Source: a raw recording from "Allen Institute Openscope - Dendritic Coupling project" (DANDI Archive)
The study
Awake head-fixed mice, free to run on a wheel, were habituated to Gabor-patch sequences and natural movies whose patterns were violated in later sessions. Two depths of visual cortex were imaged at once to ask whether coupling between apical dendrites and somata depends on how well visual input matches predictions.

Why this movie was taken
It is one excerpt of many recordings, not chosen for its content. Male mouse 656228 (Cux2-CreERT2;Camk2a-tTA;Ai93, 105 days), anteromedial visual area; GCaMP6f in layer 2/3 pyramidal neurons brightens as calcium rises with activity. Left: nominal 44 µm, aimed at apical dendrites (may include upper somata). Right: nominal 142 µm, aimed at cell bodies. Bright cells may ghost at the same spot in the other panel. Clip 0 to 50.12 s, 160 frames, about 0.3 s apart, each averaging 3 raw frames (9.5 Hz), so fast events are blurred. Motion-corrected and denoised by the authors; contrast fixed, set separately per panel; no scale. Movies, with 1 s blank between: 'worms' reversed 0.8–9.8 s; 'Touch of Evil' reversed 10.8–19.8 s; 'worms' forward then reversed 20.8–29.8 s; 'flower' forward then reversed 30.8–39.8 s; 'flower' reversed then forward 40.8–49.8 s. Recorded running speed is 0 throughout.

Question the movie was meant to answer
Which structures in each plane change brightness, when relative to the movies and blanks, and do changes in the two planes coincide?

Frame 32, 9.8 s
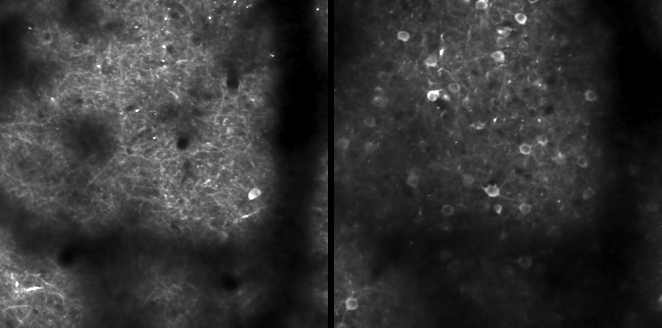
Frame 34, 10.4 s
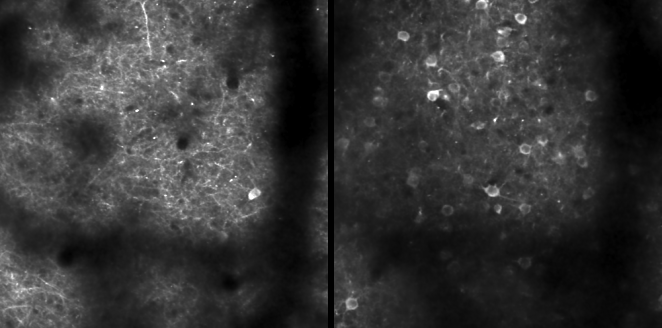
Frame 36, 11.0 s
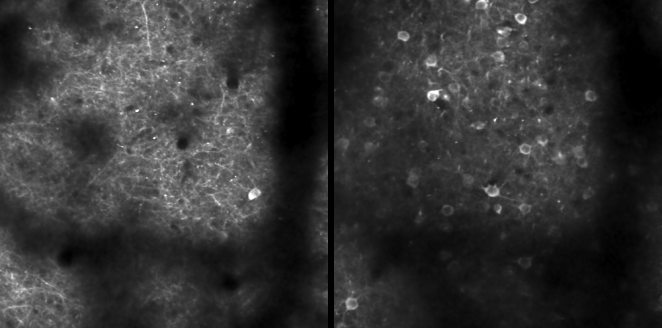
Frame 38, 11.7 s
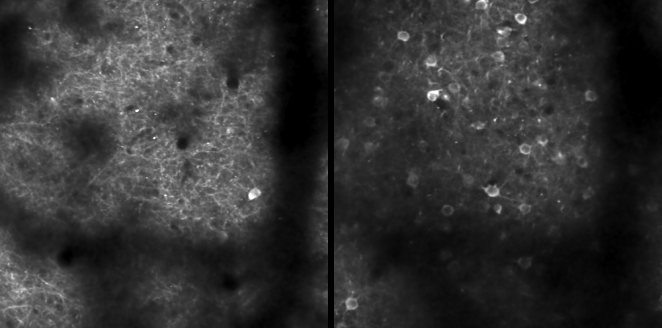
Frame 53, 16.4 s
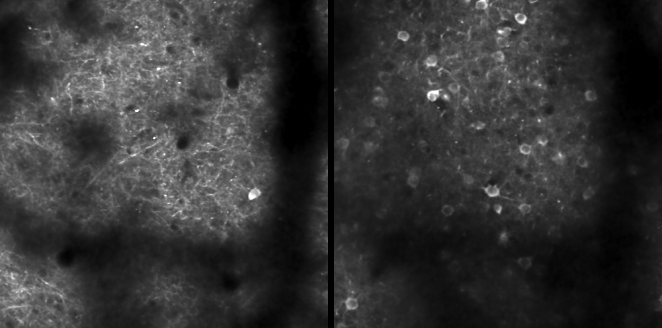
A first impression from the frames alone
Three structures fire in the same order late in movies 1, 3 and 5, at nearly the same delays. Seen in frames and notes: the puncta row and deep punctum brighten at about 8.5, 28.7 and 48.5 s. The upper soma follows at about 9.5, 29.6 and 49.5 s, each time roughly 1 s later. The fork precedes both at 7.6 s (weak), 27.4-27.7 s (weak) and 46.7-47.3 s (strong). Puncta and soma therefore recur about 7.7-7.9 s and 8.7-8.8 s into movies 1, 3 and 5, but are not reported late in movies 2 and 4. Two of these are 'worms' presentations, which might end on the same scenes if the reversed second half retraces the first. The third is 'flower', so a fixed scene cannot explain all three. Inference: a timed or anticipatory ensemble sequence, a slow rhythm near 20 s, or chance. Against it, the fork also fires at 3.2 s and the upper soma at 0.9, 3.2, 32.5 and 45.1 s, outside the sequence, and only three cycles exist.

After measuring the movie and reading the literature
Three-structure firing order recurs, probably partly by chance
A few cell parts in one mouse's visual cortex lit up in the same order near the end of three of five films, but one link is weak, the order did not recur in clips from two other days, and repeated film content plus chance can explain it.

The first reader saw a shallow fork, then a row of puncta with a deep punctum, then a deep soma, brighten in that order late in movies 1, 3 and 5.

What would decide the cause could not be run: traces over the whole session, pupil, gaze and the film frames were unavailable. The search-corrected tests came out against a timed ensemble.

The order itself is seen in 3 of 5 movies. The deep punctum peaks 8.0, 7.9 and 7.7 s after movie onset. The shallow puncta match it (r=0.96) at another position, so they are probably one source. The soma rises 1.32, 0.97 and 1.18 s later. The fork precedes each time, but its first event is a tenth of its largest, and it also fires at 3.2 s. Motion, repeated frames and ghosts are excluded. Averaging three raw frames blurs by 0.3 s and could not create 1 s lags; the short excerpt, with three cycles, is the main hazard.

Tested alone, each link is unusual: p=0.014 for the soma and 0.007 for the fork. Both were chosen after looking. Searching all 130 units gives one ordered repeating pair against 0.155 expected, p=0.155, and none in the 4 other movies. Movies 1 and 3 both end with 'worms' in reverse and plausibly share scenes. In 2 of 2 other clips of this mouse the fork was silent and the order absent, one of them including the same 'flower' film. Small depth differences and weak same-content repeatability limit that evidence.

A related pattern is left open. In three same-mouse clips 4, 3 and 4 unmerged units recur at one delay in three or more movies, more than rotations give. The punctum fired 7.2-8.0 s into 4 of 5 movies ten days earlier, but at other delays three days earlier. Merging correlated units and counting shared content once leaves 4 units against about one, with p from 0.005 to 0.165. The most striking neuron, firing near 3 s in 5 of 5 movies of one clip, is ordinary (p=0.60) once shared content is counted, and at chance in the other two clips. No unit qualifies in the two other mice after merging.

My view: real sparse events; the sequence is probably assembled from one reliable source, shared content and chance (68%). Content-independent delay tuning stays possible in this mouse (12%). Nearest known is elapsed-time coding in higher visual and parietal cortex (PMC13496207), at shorter intervals; new, if real, would be sharp events 7-8 s into different films.

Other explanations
(a) Content-independent delay tuning in a few AM cells (about 12%). For: raw excess of units locked to 10 s in three same-mouse clips. Against: only 4 merged units in all, setting-dependent p, preferred delay differs between days, and the clearest single neuron is not significant once shared content is counted.
(b) Purely stimulus-driven (about 11%). Second halves of movies 1 and 3: similarity 0.178 against a mean of 0.042 for different content, but different-content pairs reach 0.423. 'Flower' shares no content, and repeating it on another day did not reproduce the order, though depth differed by a few micrometres.
(c) Arousal or eye movements time-locked to the movies (about 7%). Running is zero; pupil and gaze unavailable. No consistent late population burst.
(d) 20 s intrinsic rhythm (about 1%). Three cycles only; not testable in 50 s.
(e) Processing artefact (about 1%). Motion, frame repeats and same-spot ghosts excluded. Averaging three raw frames blurs onsets to about 0.3 s, far less than the 1 s lags, so it could not create the order. Denoising cannot place events 20 s apart. The 50 s excerpt is the real risk: three cycles let chance look regular.

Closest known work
Nearest, opened in passages: PMC13496207. Passive mice, PM and parietal cortex; heterogeneous kinetics give a population code for elapsed time. Same: timing signals in higher visual cortex. Differs: ISIs of 0.5-2.5 s and ramps. Left as new, if real: sharp single events 7-8 s into different films in AM.
PMC10849505 (opened in passages): L2/3 V1 after sequence training; activity when an omitted element was expected and temporally specific activity in the gray period. Differs: short static-image sequences, V1.
PMC10619982 (opened in passages): movie-fields, largely kept in visual cortex when frames are scrambled. Differs: tied to one movie.
PMC10860604 (opened in passages): somata and apical dendrites under pattern violation; no movie timing in those passages.
PMC10212951 (abstract only): stimulus-specific response sequences in monkey visual cortex.

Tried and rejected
Motion, frame repeats and ghosting. A population-wide movie-position code: not raised in any of five clips at p<0.05. An ensemble around the punctum: no unit besides the soma. The fork p printed as 0 in a check was discarded because the 7.6 s event fell below threshold; rerun in a check. My earlier reading of the V dendrite and the deep trunk as one neuron with 7 s tuning is withdrawn for this clip: at 28.7 s the dendrite rises 0.80 while the trunk shows 0.05, so they may be different cells or a local dendritic event; and trunk timing is not beyond chance here. The same-content control is only partly informative: same-content halves are clearly more alike in main and rec_15985583 (other3), weakly or not in the others, and less alike in rec_15984934 (0.076 against 0.142), so failure to repeat is weak evidence. Unmerged other6 units (r 0.46-0.68) and other4 units (r up to 0.71) are not independent.

